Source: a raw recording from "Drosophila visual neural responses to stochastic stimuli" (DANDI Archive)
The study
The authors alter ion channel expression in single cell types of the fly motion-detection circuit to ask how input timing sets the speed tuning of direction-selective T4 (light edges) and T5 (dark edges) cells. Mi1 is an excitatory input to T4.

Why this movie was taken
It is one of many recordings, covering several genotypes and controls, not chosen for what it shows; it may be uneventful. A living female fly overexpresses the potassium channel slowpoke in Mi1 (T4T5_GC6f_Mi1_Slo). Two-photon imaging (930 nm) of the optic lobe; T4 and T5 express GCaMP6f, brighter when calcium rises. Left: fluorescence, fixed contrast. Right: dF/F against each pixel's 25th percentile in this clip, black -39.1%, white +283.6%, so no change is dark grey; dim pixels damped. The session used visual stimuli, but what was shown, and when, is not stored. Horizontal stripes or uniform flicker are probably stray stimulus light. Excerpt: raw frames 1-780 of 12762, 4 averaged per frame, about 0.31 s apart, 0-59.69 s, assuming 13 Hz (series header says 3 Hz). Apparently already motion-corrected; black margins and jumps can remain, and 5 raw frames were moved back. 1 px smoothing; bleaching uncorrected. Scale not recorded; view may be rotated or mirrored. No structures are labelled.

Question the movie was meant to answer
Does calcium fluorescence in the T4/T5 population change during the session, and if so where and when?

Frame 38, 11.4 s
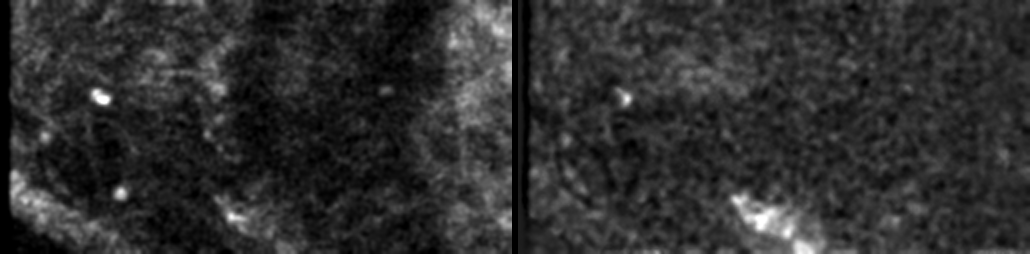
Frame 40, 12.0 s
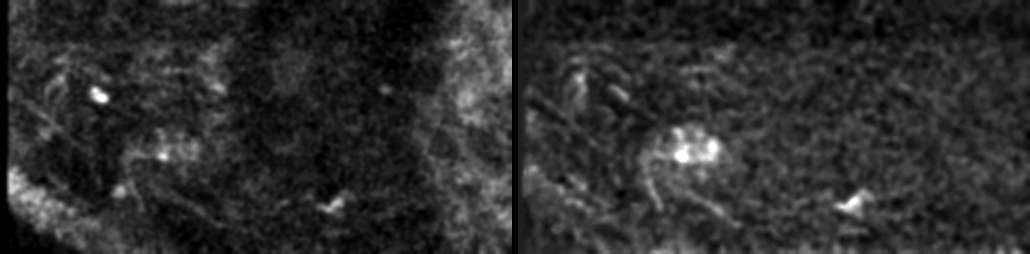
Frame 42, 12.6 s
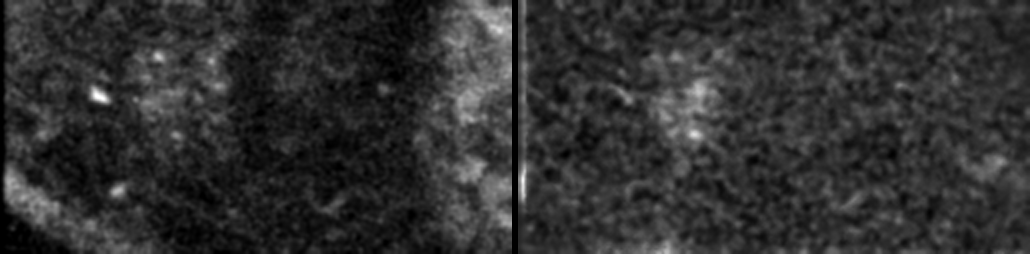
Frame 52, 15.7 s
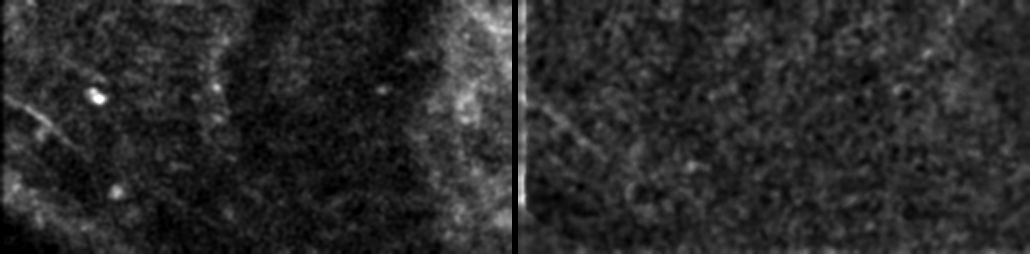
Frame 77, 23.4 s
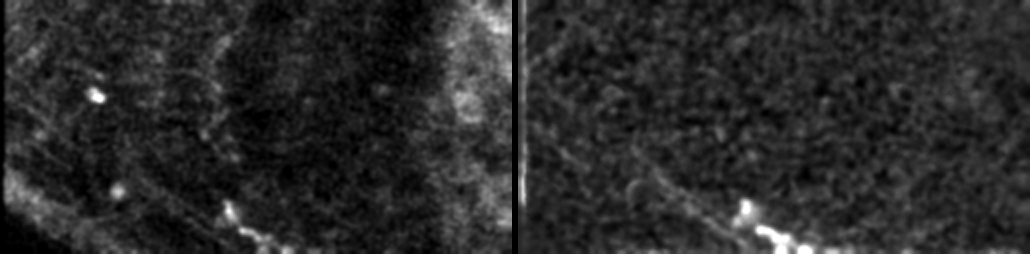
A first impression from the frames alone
The band that responds switches when the sweep reverses direction. Seen: inward sweeps (about 11-13 s and 23-25 s) run mainly through outer-band arbors. Outward sweeps (33.5-35.1 s and 45.5-47.1 s) run mainly through border-band arbors, while the outer band along the same path stays nearly silent. Established: T4/T5 terminals are sorted by preferred direction into lobula plate layers, and neighbouring layers carry opposite horizontal directions. Inference: the band furthest from the probable cell-body zone would be layer 1 (front-to-back) and the border band layer 2 (back-to-front). That assigns visual direction and layer identity in an unlabelled recording, and shows direction selectivity survives with slowpoke overexpressed in Mi1, at least in whichever of T4 or T5 responds.

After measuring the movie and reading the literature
Neighbouring bands respond to opposite directions of motion
In this fly's motion-detection centre, a wave of activity running one way lights up one strip of nerve endings and a wave running the other way mainly lights up the strip beside it, which fits the known sorting of motion-sensing cells by direction and was also clear in 2 of 5 other flies, one of them a control.

Three tests this claim deserves could not be run: no stimulus log, no layer marker, and only the first 780 of 12762 raw frames were decoded. Visual direction and layer names are therefore inferred; what follows is a pattern seen in 3 of 6 flies.

The lobula plate receives T4 and T5 terminals sorted into four layers by preferred direction: front-to-back, back-to-front, up and down (PMC5582866). The first reader saw calcium waves that ran through one strip of terminals when moving inward and the neighbouring strip when moving outward.

All four complete waves in this movie do so. Two inward waves give mean peaks of 1.34 and 1.39 dF/F in the outer band against 0.43 and 0.53 in the border band; two outward waves give 0.38 and 0.29 against 1.71 and 0.73. Without drawn bands, outward responses lie about 45 px to the right. A fifth wave, seen only at its start, returns to the outer band. The preference is not absolute: the outer band's inner end responds in the third wave, that wave's front is poorly fitted, and the fourth wave also drives the bands beyond the gap.

The pattern is clear in a second Mi1-slowpoke fly and in the control. Over these three flies, 38 of 38 row blocks shift the same way between opposite directions, whereas same-direction pairs shift both ways. Overlap is less clean: in the control the two waves I take for light edges overlap as much as a same-direction pair. Three movies did not resolve the bands. Events occur at the same times in four of the five others, which makes them stimulus-driven.

In five of six movies the background is raised after waves one and three and back to or below its start after two and four, and in four other flies a lower-left band, probably T4 dendrites, favours waves one and three; in this movie it does not. The likely order is light in, dark in, light out, dark out, so both T4 and T5 would switch. That is inference.

Frame averaging, baseline scaling and the small residual shifts could not move activity sideways by 45 px and back. Dim-pixel scaling does make amplitudes hard to compare between bands.

Layers 1 and 2 are a plausible naming, not a shown one. Slowpoke in Mi1 leaves direction sorting visible in 2 of 3 such flies; whether tuning is weaker cannot be told from one pass per condition. Direction-sorted terminals have been imaged before (PMC5047565), and the source paper, which could not be opened, appears to assume them. This is a sound example of a known map.

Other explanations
1. Focal-depth or registration change exposes a different band (about 4%). For: registration jump at frames 40-41; 91 shifted raw frames in rec_15983229; E-A +35 px there. Against: residual shifts here up to about 3.5 px against a 45 px effect; order outer, outer, border, border, outer; same sign in three flies.
2. Bands differ by edge polarity, T4 against T5, not by direction (about 3%). Against: A vs C and B vs D, each probably one polarity, still separate in 38/38 blocks over three flies. For: light-edge pairs overlap more than dark-edge pairs in two of the three.
3. Layer naming wrong (3/4 rather than 1/2, or reversed), leaving the switch intact (about 25%). For: D and B recruit third and fourth bands.
4. Adaptation of the outer band (about 2%). Against: it responds again at 192-195 and the border band is weak in A and B.
5. Spontaneous or movement-related waves (under 1%). Against: shared times across flies.
Processing: averaging 4 raw frames (0.31 s) blurs the front but cannot move it 45 px sideways. The 25th-percentile dF/F scaling inflates size in dim pixels, so amplitudes between bands are not strictly comparable; the reversal of the ratio within the same bands cannot come from it. The 60 s excerpt gives one sweep per direction and probable edge type. The dF/F panel saturates, which affects amplitude and overlap in checks but not a check, made from the fluorescence panel.

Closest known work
Nearest opened: PMC5047565, two-photon GCaMP5 imaging of T4/T5 terminals with topographic maps of the four cardinal directions. Same: regions of the lobula plate separate by motion direction. Differs: gratings, no upstream manipulation, no travelling front. Left as new: only the qualitative persistence of the pattern in Mi1-slowpoke flies (2 of 3) and reading edge type from stray light.
PMC5582866 (opened passages): layers 1-4 carry front-to-back, back-to-front, up, down; T4 ON, T5 OFF, citing Maisak et al. 2013. Differs: spot stimuli, no Mi1 manipulation.
PMC7069908 (opened passages): review, same layout, Mi1 as T4 input.
PMC5997761, PMC6361130 (opened passages): restate the layer map; developmental studies.
PMC13211874 (opened passages): C2/C3 feedback; different manipulation.
Maisak et al. 2013 not opened; known only as cited by these.

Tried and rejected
Per-pixel direction correlation: weak (0.31-0.53 in clear movies), not used as proof. Overlap: threshold-dependent, and in the control light-edge overlap is as high as same-direction overlap; not used as main evidence. Whole-field front slope: fails for sweep C here and for A and C in the control. Upper-left fibre and lower-left band in this movie: no clear edge-type signal. Early event at frames 1-8: not a directed sweep, left out. Source paper: not available.

